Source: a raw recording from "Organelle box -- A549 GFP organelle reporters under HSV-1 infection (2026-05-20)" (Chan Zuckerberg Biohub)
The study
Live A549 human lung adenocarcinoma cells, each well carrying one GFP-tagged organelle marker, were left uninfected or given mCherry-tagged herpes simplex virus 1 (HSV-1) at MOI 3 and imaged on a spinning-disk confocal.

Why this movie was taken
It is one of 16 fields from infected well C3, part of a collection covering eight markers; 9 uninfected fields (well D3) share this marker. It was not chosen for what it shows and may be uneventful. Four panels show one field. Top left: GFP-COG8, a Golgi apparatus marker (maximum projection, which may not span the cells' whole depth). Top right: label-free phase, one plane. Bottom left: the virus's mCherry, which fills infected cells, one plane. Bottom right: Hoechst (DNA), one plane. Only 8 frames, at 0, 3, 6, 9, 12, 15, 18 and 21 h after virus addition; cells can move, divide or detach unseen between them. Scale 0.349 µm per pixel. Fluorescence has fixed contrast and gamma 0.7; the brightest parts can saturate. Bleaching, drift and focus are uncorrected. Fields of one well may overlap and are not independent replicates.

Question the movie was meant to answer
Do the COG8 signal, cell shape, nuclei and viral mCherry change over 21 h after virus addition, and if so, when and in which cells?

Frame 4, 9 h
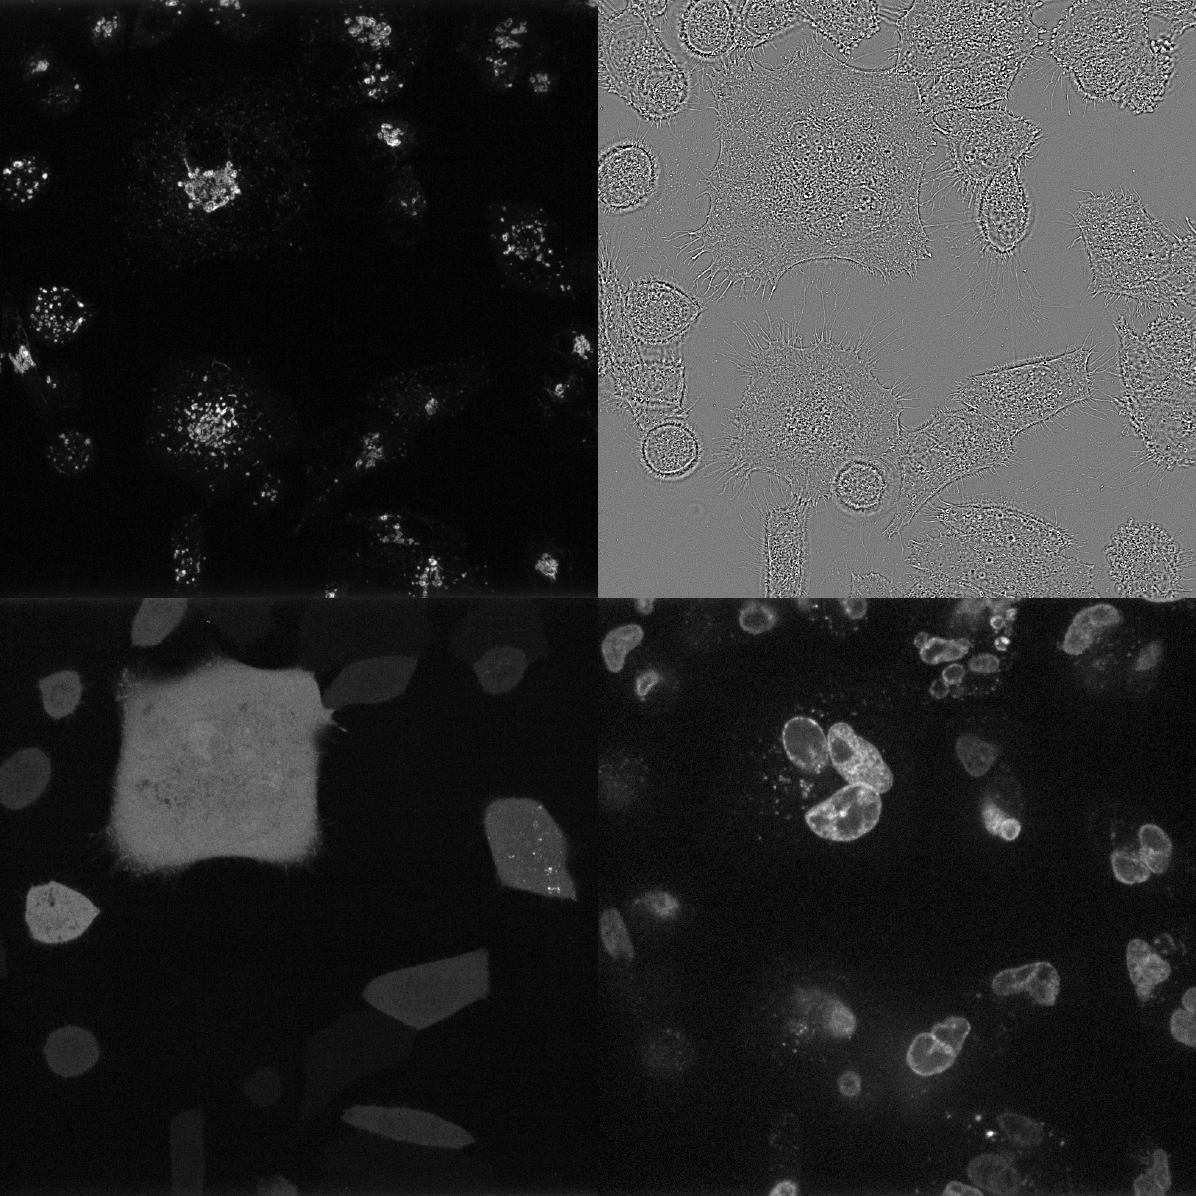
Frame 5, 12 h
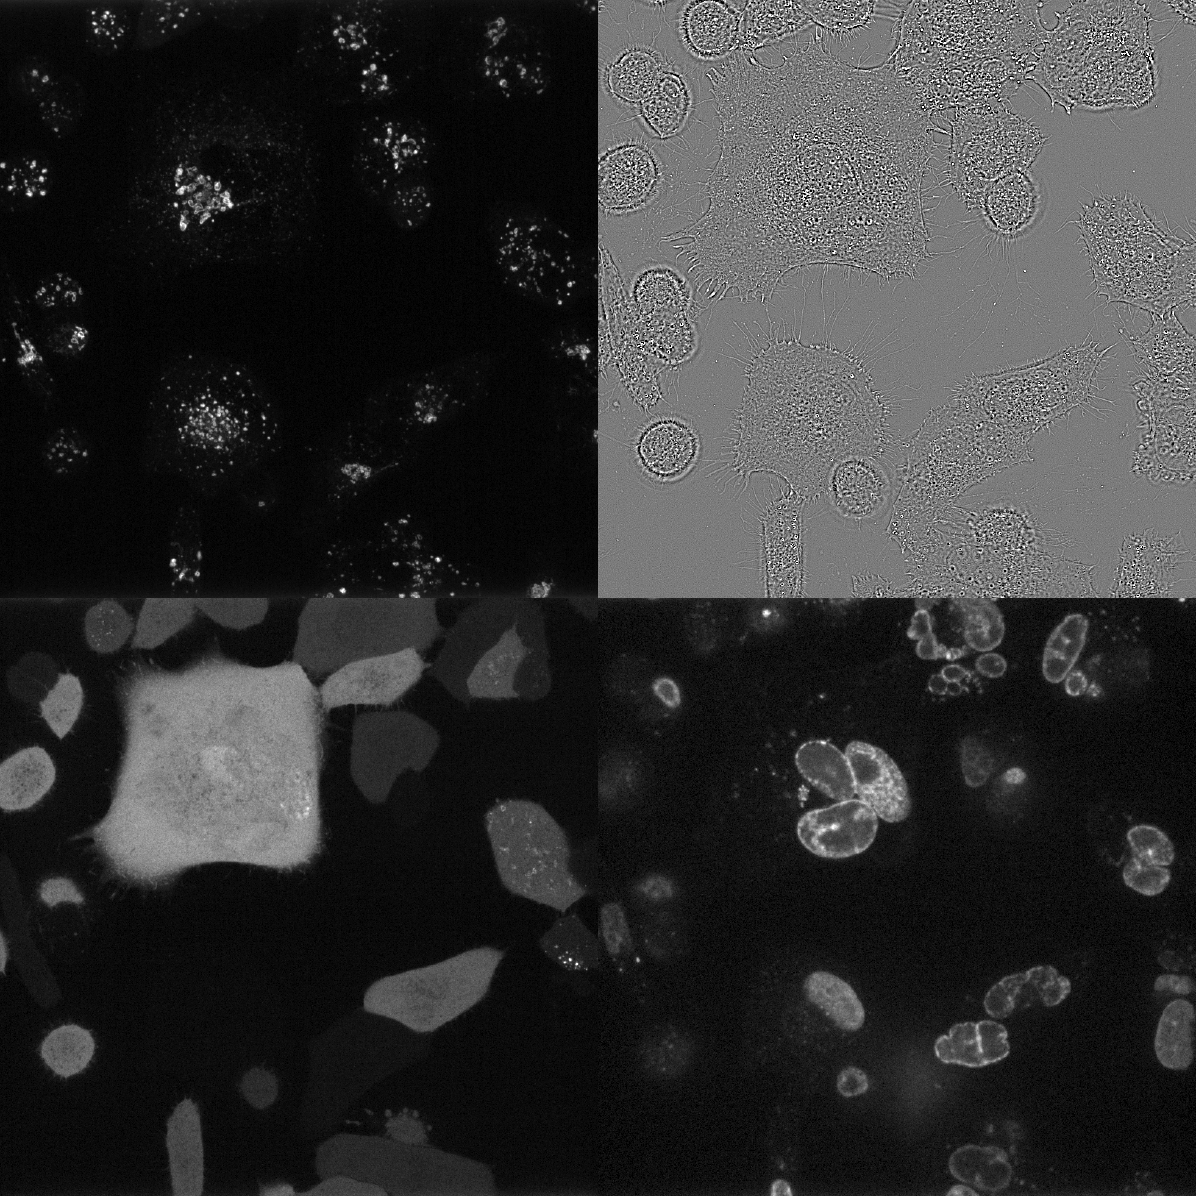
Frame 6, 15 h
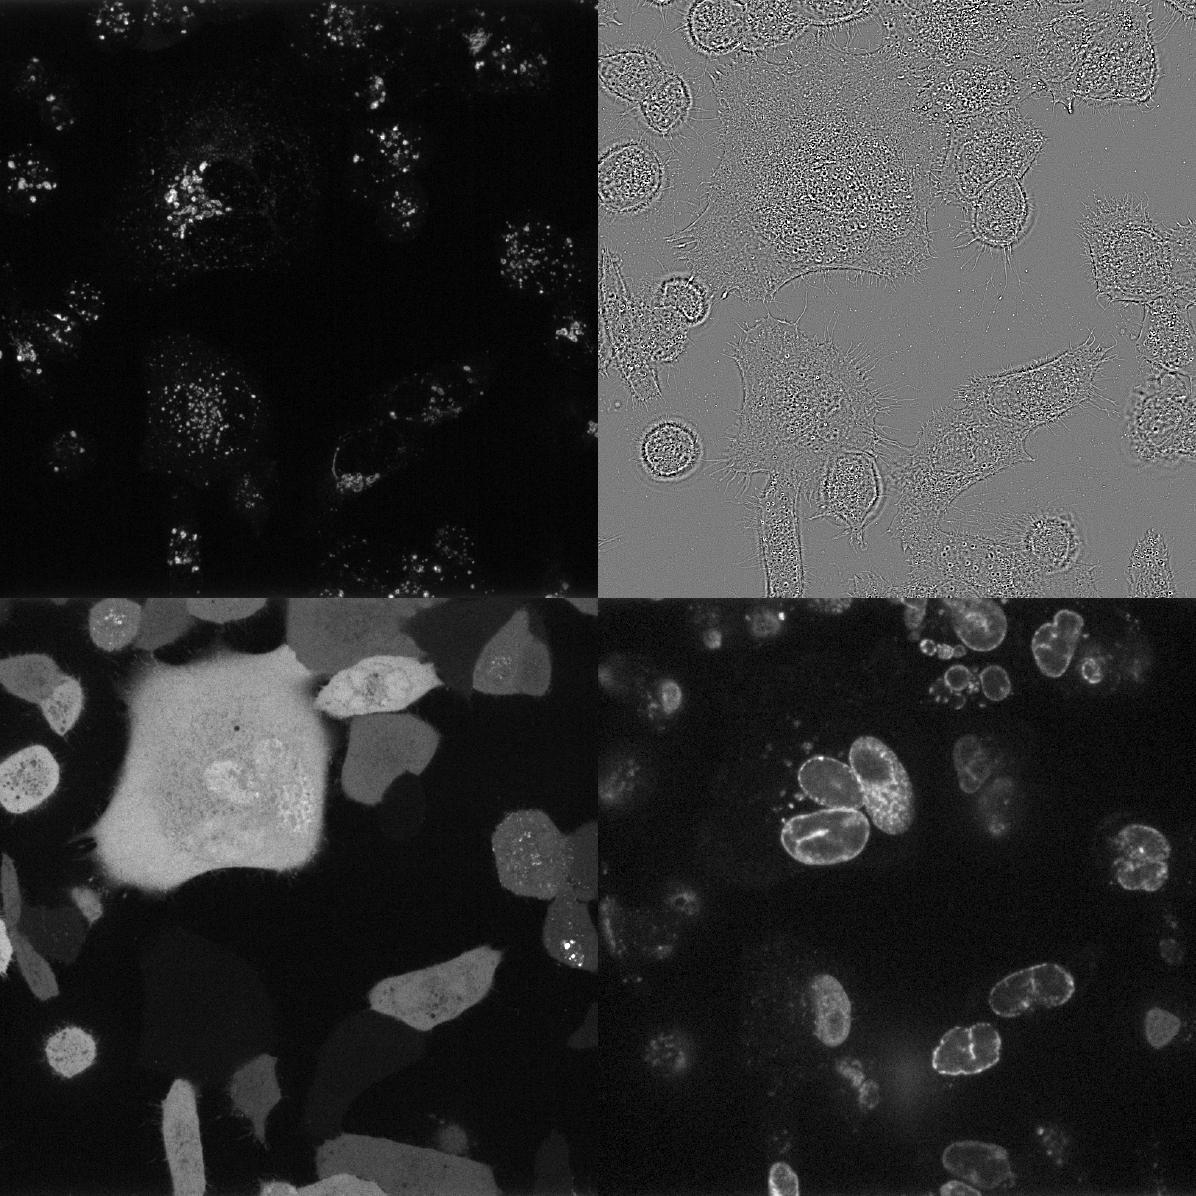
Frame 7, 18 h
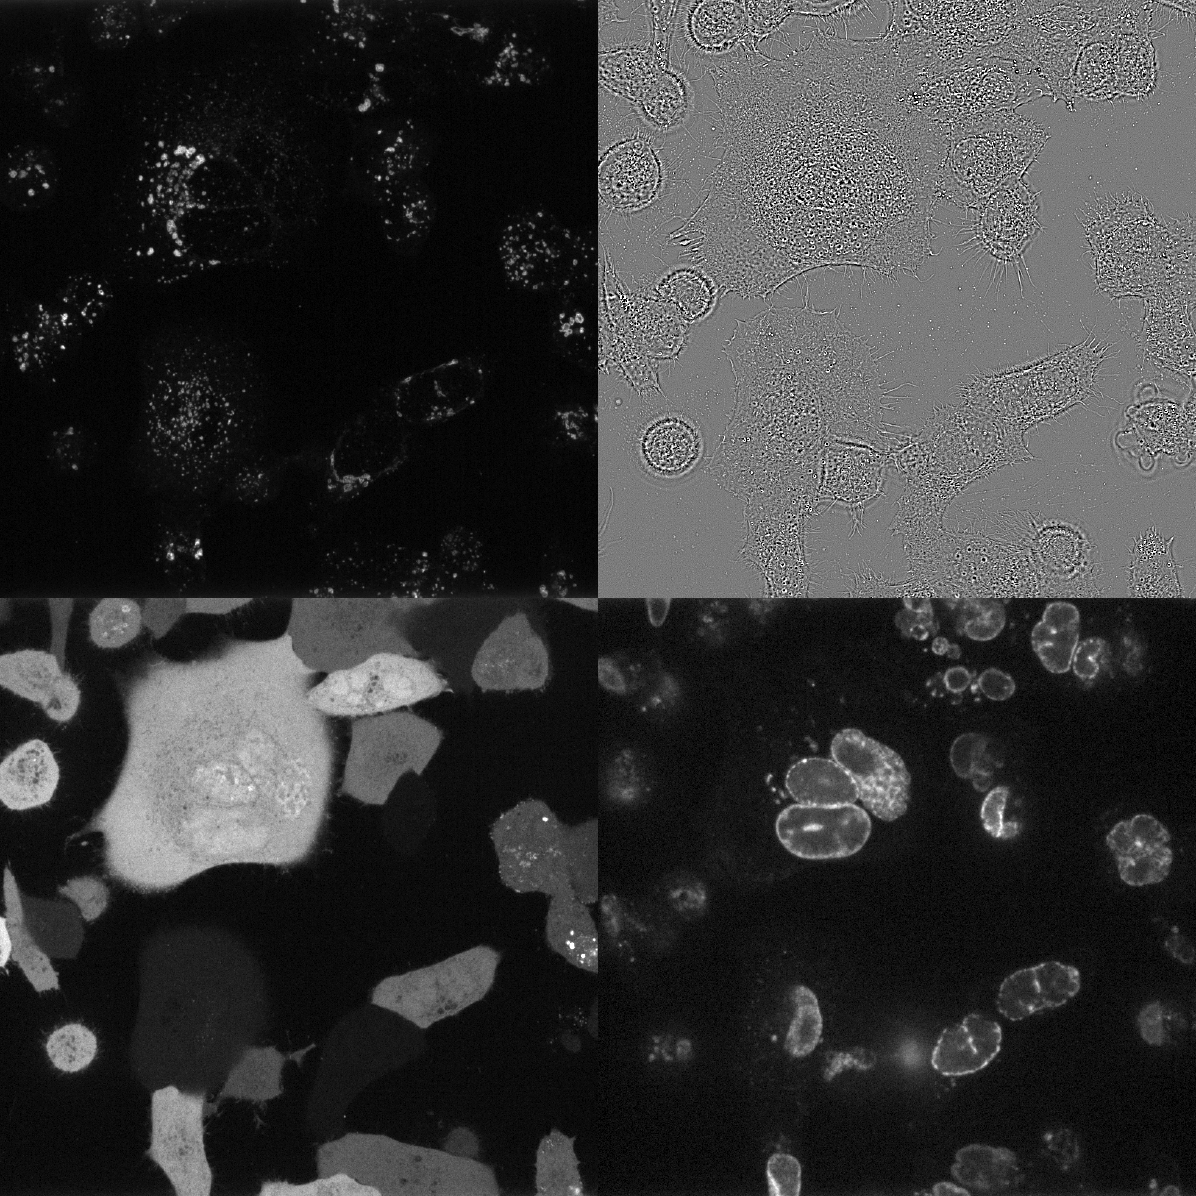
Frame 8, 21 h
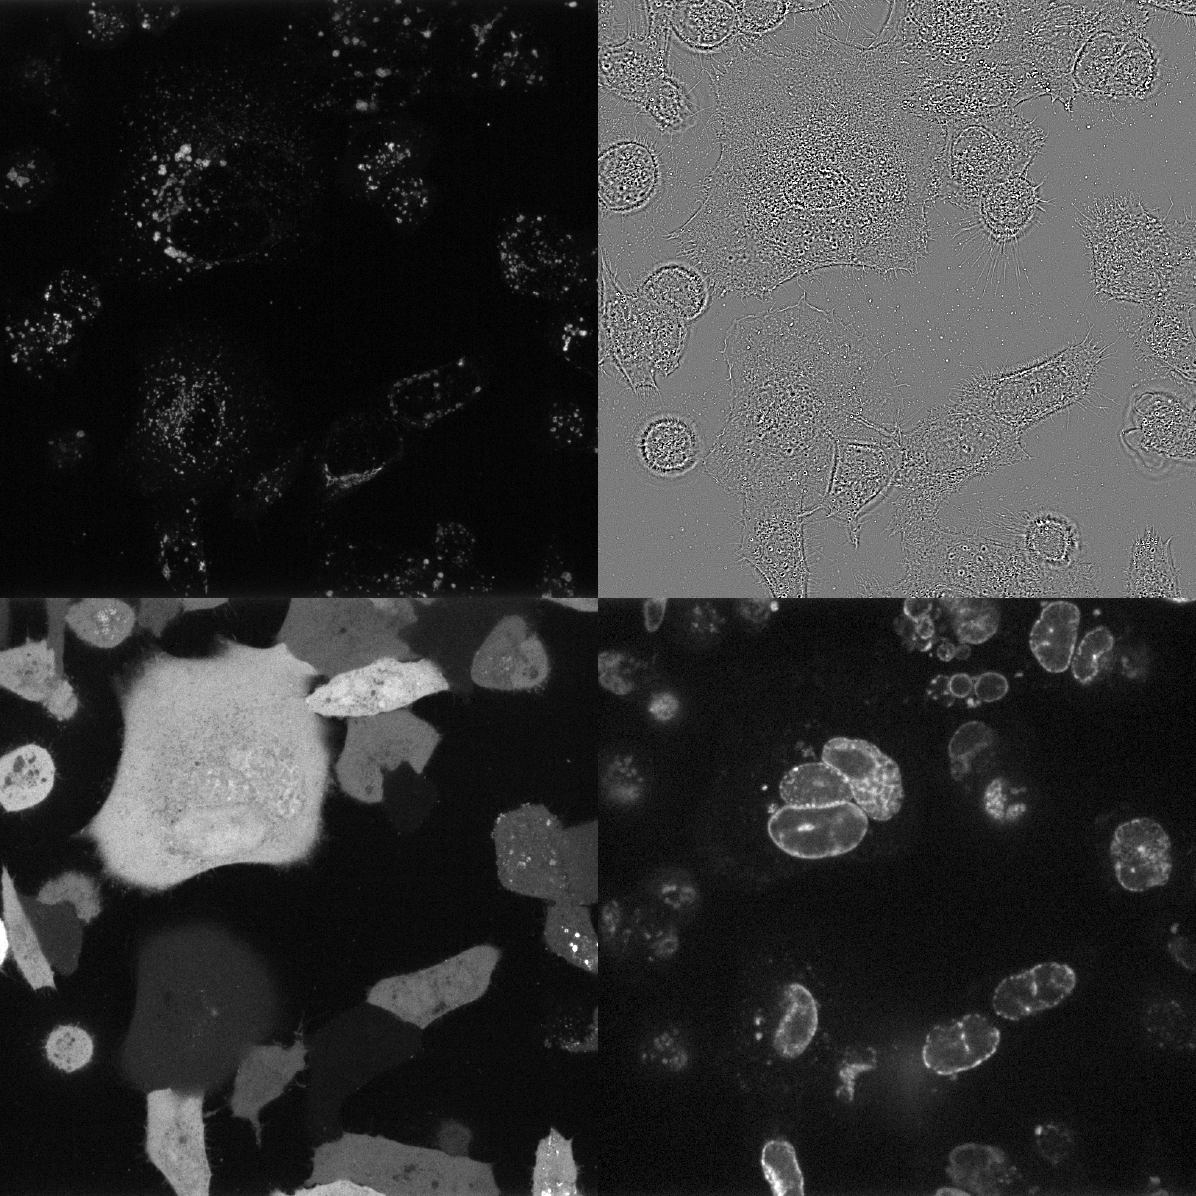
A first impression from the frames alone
Nuclei sharing one cytoplasm stay in different states of viral remodelling for 12 h. From 9 h one nucleus is hollow with rim chromatin, one is partly cleared, and one stays granular or honeycombed; the granular one is still distinct at 21 h. All three have the same cytoplasmic pool of viral protein, so cytoplasmic factors alone cannot set the nuclear state. Inference: the state depends on something nucleus-autonomous, such as the number of viral genomes each nucleus received, genome silencing, ploidy, or cell-cycle phase at fusion. This is a natural heterokaryon test of whether infection stage is set in cis.

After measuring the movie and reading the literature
Fused cells' nuclei hollow out unequally after herpes infection
In 2 of 4 many-nucleus cells examined after herpes infection, one nucleus kept granular DNA around a single dark hole while its neighbours, in the same cytoplasm, had been largely emptied of DNA in the one optical slice that was filmed.

The tests that would settle the cause cannot be run here: there is no Hoechst z-stack, no genome label and no staining of viral regulators. What follows concerns one optical slice.

HSV-1 builds replication compartments in the nucleus and pushes host chromatin to the rim. In this field three cells, each with its own nucleus and Golgi at 0 and 3 h, are one flat cell by 6 h, evenly filled with the virus's mCherry.

Their nuclei differ. At 6 h nucleus A is 44% cleared of Hoechst, B 6% and C 1%. By 9 h B has reached 65%, and A and B then both become hollow. C reaches 22% at 9 h and 37-43% at 15-21 h, without a dominant rim. B exceeds C under every threshold and outline tried; A does so with a common threshold, but not always with a threshold set from its own dim signal. So three states hold at 9 h and two later, with 1 of 3 nuclei lagging. C is not arrested: its dark compartment grows from 33 to 125 um2 by 18 h, then measures 96 um2. mCherry enters it nearly as much as the others.

Across four infected fields of one well I examined four multinucleate cells. A persistent laggard is present in 2 of 4. In C_3_15 one granular nucleus is 37, 49 and 53% cleared at 9, 12 and 15 h against 55-96% in two measured companions, though its arm holds 12-17% less mCherry. Two cells go the other way. In C_3_1 two cells of unequal mCherry fuse and both nuclei are hollow at 12 h (79 and 85%). In C_3_10 the pair differs at 9 h (45 vs 75%) and converges by 12-15 h. Uninfected fields have medians of 7-14% but no syncytia.

The single slice could have produced part of this. In C_3_1 a nucleus hollow at 12 h looks granular by 18 h as its cell rounds. Against it, C keeps its pattern in five frames of a flat cell and has the largest section at 18 h. I give the optical reading 25-30%.

The interpretation is wider than the evidence. The founders were separate until 3-6 h. Onset of expression is known to differ by more than 3 h between cells, and few genomes start replication per cell. Such a head start suffices, without silencing or ploidy. B and C, equally uncleared at 6 h and then diverging, favour something carried by the nucleus (inference), but mCherry's identity is unknown and does not stand for viral regulators.

Nearest opened paper: PMC5671993, on separate cells. What is left as new is persistence after fusion in 2 of 4 cells. The record does not report it; an older binucleate-cell study recalled from memory could not be opened.

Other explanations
1. Optical section: C and its counterpart cut through the chromatin shell or tilted. About 25-30%. For: a single Hoechst slice; in C_3_1 a nucleus hollow at 12 h (0.79) looks granular at 15-18 h (0.58, 0.32) as its cell rounds (the 18 h mask is imperfect), so the look can arise without an early stage. Against: five frames in a flat cell, sharp contour, largest section of the three at 18 h (557 vs 527 and 327 um2), a compartment enlarging in the same plane. Not excluded.

2. Late fusion, C having less time in common cytoplasm. Likely contributes: fusion falls between 3 and 6 h and A is already 44% cleared at 6 h. Not sufficient alone: B was as uncleared as C at 6 h (0.06, 0.01) but 0.65 at 9 h; the order in which B and C joined is unseen.

3. Cytoplasmic gradient or position. For: in C_3_15 the lagging nucleus sits in an arm with 12-17% less mCherry. Against: in the main cell the nuclei touch and mCherry is even.

4. Ploidy, cell cycle, chromatin amount. Untestable; integrated Hoechst of B and C at 6 h is 130 and 112, but one slice does not give DNA content.

5. Bleaching, scaling, saturation: under 3%; nuclei in the same frame are compared and saturated pixels were about 0-0.2% from 6 h.

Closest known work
Nearest opened: PMC5671993 (passages): onset of viral gene expression differs by more than 3 h between cells; so nuclei would be asynchronous before fusing. What is left as new: that a difference can persist about 12 h after the cytoplasm is shared, in 2 of 4 cells.
PMC6546242 (opened): single-digit numbers of genomes start replication, most compartments start from single genomes, compartments differ within one nucleus, early proteins may not be shared equally. No nucleus comparison in one cytoplasm in the passages read.
PMC5161387 (opened): number of genomes starting replication varies between separate cells.
PMC6832731 (opened) and PMC12818678 (opened): compartments coalesce, chromatin moves to the rim, nuclei enlarge. Same remodelling; no syncytia in the passages read.
PMC7948757 (opened): infection stages coexist at one time in single cells.
PMC13757682 (opened): review; syncytia only in a reference title.
PMC10535440 (not opened): UL24 mutant syncytial plaques.
de Bruyn Kops and Knipe 1994 on binucleate HSV-infected cells is recalled from memory only; the id tried was unavailable and a title search did not return it. It may be closer.

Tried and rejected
Automatic watershed leaked between touching nuclei in the main cell and in C_3_15 at 12-15 h; replaced by hand outlines and ellipses (the ellipses fit approximately and clip or overrun some edges). Population masks omit many clustered infected nuclei and were used only for uninfected medians. mCherry at 3 h is within about 1 grey level of background at all three sites, so the first infected founder is unknown. 'Different states for 12 h' rejected for A versus B. 'Cytoplasmic factors alone cannot set the state' rejected as too strong: pre-fusion history suffices. An earlier wording that the fused pair in C_3_10 was nearly concordant is corrected: it differed at 9 h and then converged.

